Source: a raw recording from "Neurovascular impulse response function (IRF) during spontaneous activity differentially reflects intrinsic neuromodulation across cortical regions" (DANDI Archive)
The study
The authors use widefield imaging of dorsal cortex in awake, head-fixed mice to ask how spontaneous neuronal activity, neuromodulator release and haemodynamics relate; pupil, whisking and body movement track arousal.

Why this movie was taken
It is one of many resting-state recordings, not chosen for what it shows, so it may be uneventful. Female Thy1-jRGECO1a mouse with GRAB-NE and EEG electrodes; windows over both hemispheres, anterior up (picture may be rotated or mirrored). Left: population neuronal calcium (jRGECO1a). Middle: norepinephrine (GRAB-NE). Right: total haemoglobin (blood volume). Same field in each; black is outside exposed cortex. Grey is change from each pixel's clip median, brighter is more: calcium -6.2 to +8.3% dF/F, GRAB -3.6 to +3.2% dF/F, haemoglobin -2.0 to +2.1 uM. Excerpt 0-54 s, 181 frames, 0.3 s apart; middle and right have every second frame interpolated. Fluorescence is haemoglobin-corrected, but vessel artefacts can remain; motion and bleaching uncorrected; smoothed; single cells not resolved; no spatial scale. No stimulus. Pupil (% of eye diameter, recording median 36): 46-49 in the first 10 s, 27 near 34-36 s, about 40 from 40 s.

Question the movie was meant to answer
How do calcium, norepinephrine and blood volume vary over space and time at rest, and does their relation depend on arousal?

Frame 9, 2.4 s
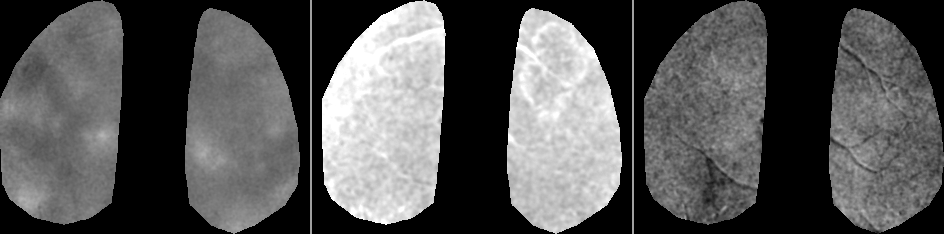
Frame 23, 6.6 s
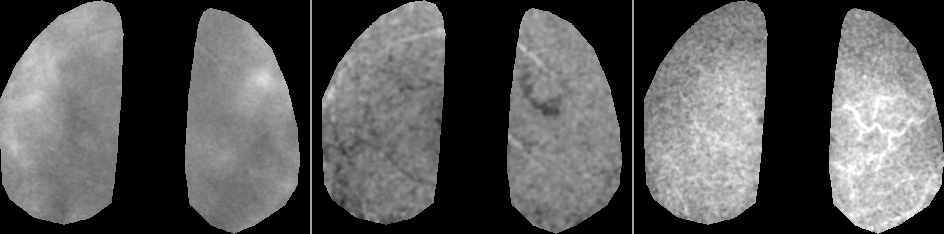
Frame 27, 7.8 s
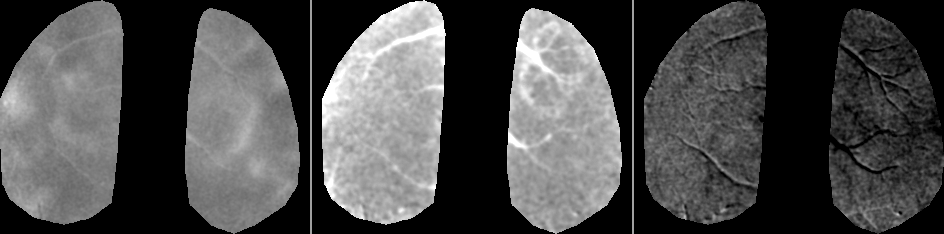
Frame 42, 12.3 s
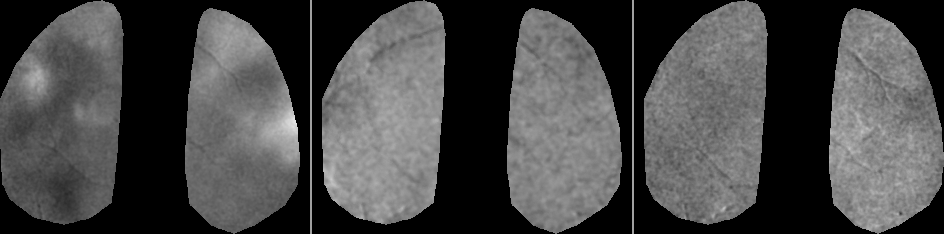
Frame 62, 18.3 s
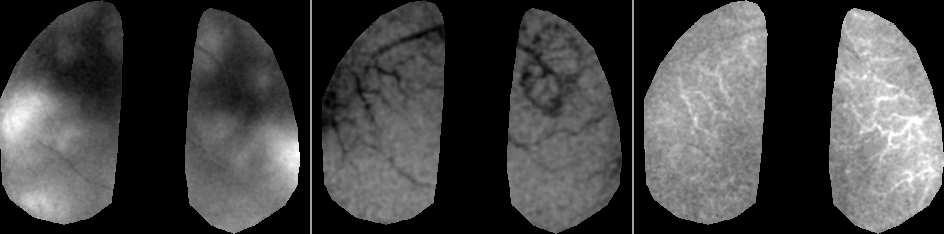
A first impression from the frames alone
Arteries and veins change in separate events, which may sort vascular responses from mechanical ones. In some frames the tortuous tree changes almost alone: bright at 6.6, 18.3, 23.1 and 36.6 s, dark at 43.2 s. In others the smooth midline-draining veins dominate: dark at 2.4, 7.8, 13.8 and 41.4 s, bright at 9.0 s. Vein events coincide with bright veins in GRAB-NE (2.4, 7.8, 13.8, 41.4 s), often with paired light-dark edges. Arterial events more often follow nearby neuronal firing. Inference: two processes are mixed in the shared blood-volume signal, arteriolar tone and venous pressure or brain movement, perhaps from body or abdominal effort. Splitting them could change how much of the GRAB-blood opposition is physiological.

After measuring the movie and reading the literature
Surface veins sometimes pale as a mouse moves
In one resting mouse, the large surface veins sometimes lose blood briefly when the animal moves, apart from image shift, but most vein changes simply share the arteries' and tissue's time course, and a similar movement response is already in print.

The reader saw a tortuous and a smooth vessel tree changing at different moments and inferred arterial tone mixed with a venous or mechanical process. The local patterns are there: blind decomposition of non-interpolated samples returns both trees and a third, edge-paired shift pattern, at the reader's times, and they hold across split halves.

They are not fully separate events. Raw artery, vein and tissue traces correlate 0.83-0.96; artery, tissue and shift histories explain 87% of vein variance. Two prominent vein frames, 7.8 and 13.8 s, are field-wide falls. Of seven vein events examined, two (5.4 and 50.4 s) remain clear outliers once delay is modelled. Local background subtraction exaggerates the opposition when veins lag tissue, so processing contributes to what the eye picks out; the per-pixel median display and 54-s excerpt do so too.

The test that matters is the reader's own refuter, one time course with a transit delay. It came out mixed. The simple vein-first lag appears in 3 of 3 movies of this mouse, but after modelling delay it survives in 2 of 3, and in 0 of 3 other mice. Event by event, main-movie dips are followed by arterial rises no more than chance (3 of 11). I therefore withdraw a fixed sequence.

What remains is a movement link. In this mouse 23 of 31 vein dips fall in above-median movement bins, against about 15 expected; in the other mice 14 of 28, against about 13. After delay correction the link persists in main and other5 but not other6. Lateral shift or blur is unlikely to be the main source in the main movie: profiles are symmetric, without bright flanks. But shift is aliased at this sampling and may itself follow movement weakly, so a contribution stays possible. Pressure or abdominal effort is an untested inference.

Arterial changes follow local calcium by 0.6-1.2 s more than veins do (main movie only), which supports that part of the reading. Bright veins in GRAB are not a mechanical mark here, since arteries show the same opposition, though its sign varies between movies. Removing vein-dark frames leaves the GRAB-blood opposition unchanged, so the proposed consequence fails.

PMC11931294 already shows draining-vein haemoglobin falling before the general rise at locomotion onset and discusses intracranial pressure. New here is only a one-mouse instance with small movements. The source paper was not available. Limits: 0.6-s samples, 2-s behaviour bins, p values at test floors, many comparisons, vessel classes from shape.

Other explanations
1) Shared course with fixed transit delay only (about 30%; the first reader's stated refuter). For: explains 73-95% of raw vein variance across movies and removes the effect in other6; in other5 and other6 vein excess follows tissue (+0.51, +0.65 at -0.6 s) as strongly as it anticipates it (-0.63, -0.51), the antiphase a delay makes. Against: main lacks the first half (+0.09) and keeps 5.4 and 50.4 s; main and other5 keep residual leads. A 0.6-s delay model cannot represent finer delays.
2) Lateral displacement or defocus (about 10%). For: 7.8 s has a large odd part (-20.7 vs 38.5 even); vein-mask mean vs shift r=-0.53; shift is undersampled and aliased. Against: even-odd r=0.24, odd parts small at 5.4, 39.6, 41.4 s, no bright flanks; vein vs |shift| 0.02; effects survive linear shift regression.
3) Two independent processes, as first read (about 5%). For: the local maps separate. Against: raw traces are largely shared.
4) Field-wide step with larger vein gain: likely for 7.8 and 13.8 s.
5) Bright veins in GRAB as a mechanical mark: not supported in the main movie, where local GRAB opposes HbT in both veins (-0.59) and arteries (-0.45), as residual absorption could. Not general: veins +0.15 (other6), +0.35, +0.16 and arteries +0.17, +0.05, +0.48 in some others.

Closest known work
Nearest: PMC11931294 (opened). In 40 awake mice and 2343 locomotion events, HbT in large draining veins drops first, before HbT rises in artery and other compartments; proposes 'space saving', discusses ICP compression. Same: vessel class, sign, order, movement link. Differs: treadmill locomotion onset, whisker region, no neural signal. Left as new: small movements off a treadmill with simultaneous calcium and NE, in one mouse, not demonstrated generally.
PMC4922613 (opened by keyword): local and global arousal-linked haemodynamics, 2-3 Hz respiratory peak; no artery/vein split in passages read.
PMC12119086 (opened by keyword): vessel occlusion accounts for much of GRAB-type signals; two-photon.
PMC4181491 (abstract): most dural vessels constrict in locomotion. PMC8802326 (abstract): fidgeting drives haemodynamics.

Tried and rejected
My earlier stronger claim, a fixed vein-then-artery sequence in 3 of 3 movies of this mouse, is withdrawn: event counts in main are at chance (3/11) and a transit delay removes other6. Spatial background subtraction can itself make veins oppose arteries when veins lag tissue, which is why I re-tested unfiltered traces.
Excluding vein-dark samples does not change GRAB-HbT opposition (-0.60 to -0.58; random removal -0.63 to -0.57); other movies shift by up to 0.09 (other4 -0.16 to -0.07). Partialling arteries gives -0.30, but arteries are part of HbT.
Pupil vs vein minimum: -0.18, p=0.30. Body vs |shift| max: 0.29, p=0.07, so shift may also follow movement. Body vs vein minimum in other mice: 0.01, -0.23, -0.27; other3 reaches -0.42 (p=0.038) before delay correction, -0.35 (p=0.19) after. Reverse lag, artery then vein, is +0.42 in other6 and +0.26 in other4, as transit predicts. Shift near 0.5 Hz may be aliased from about 2.8 Hz. First ICA plot was blank from scaling.

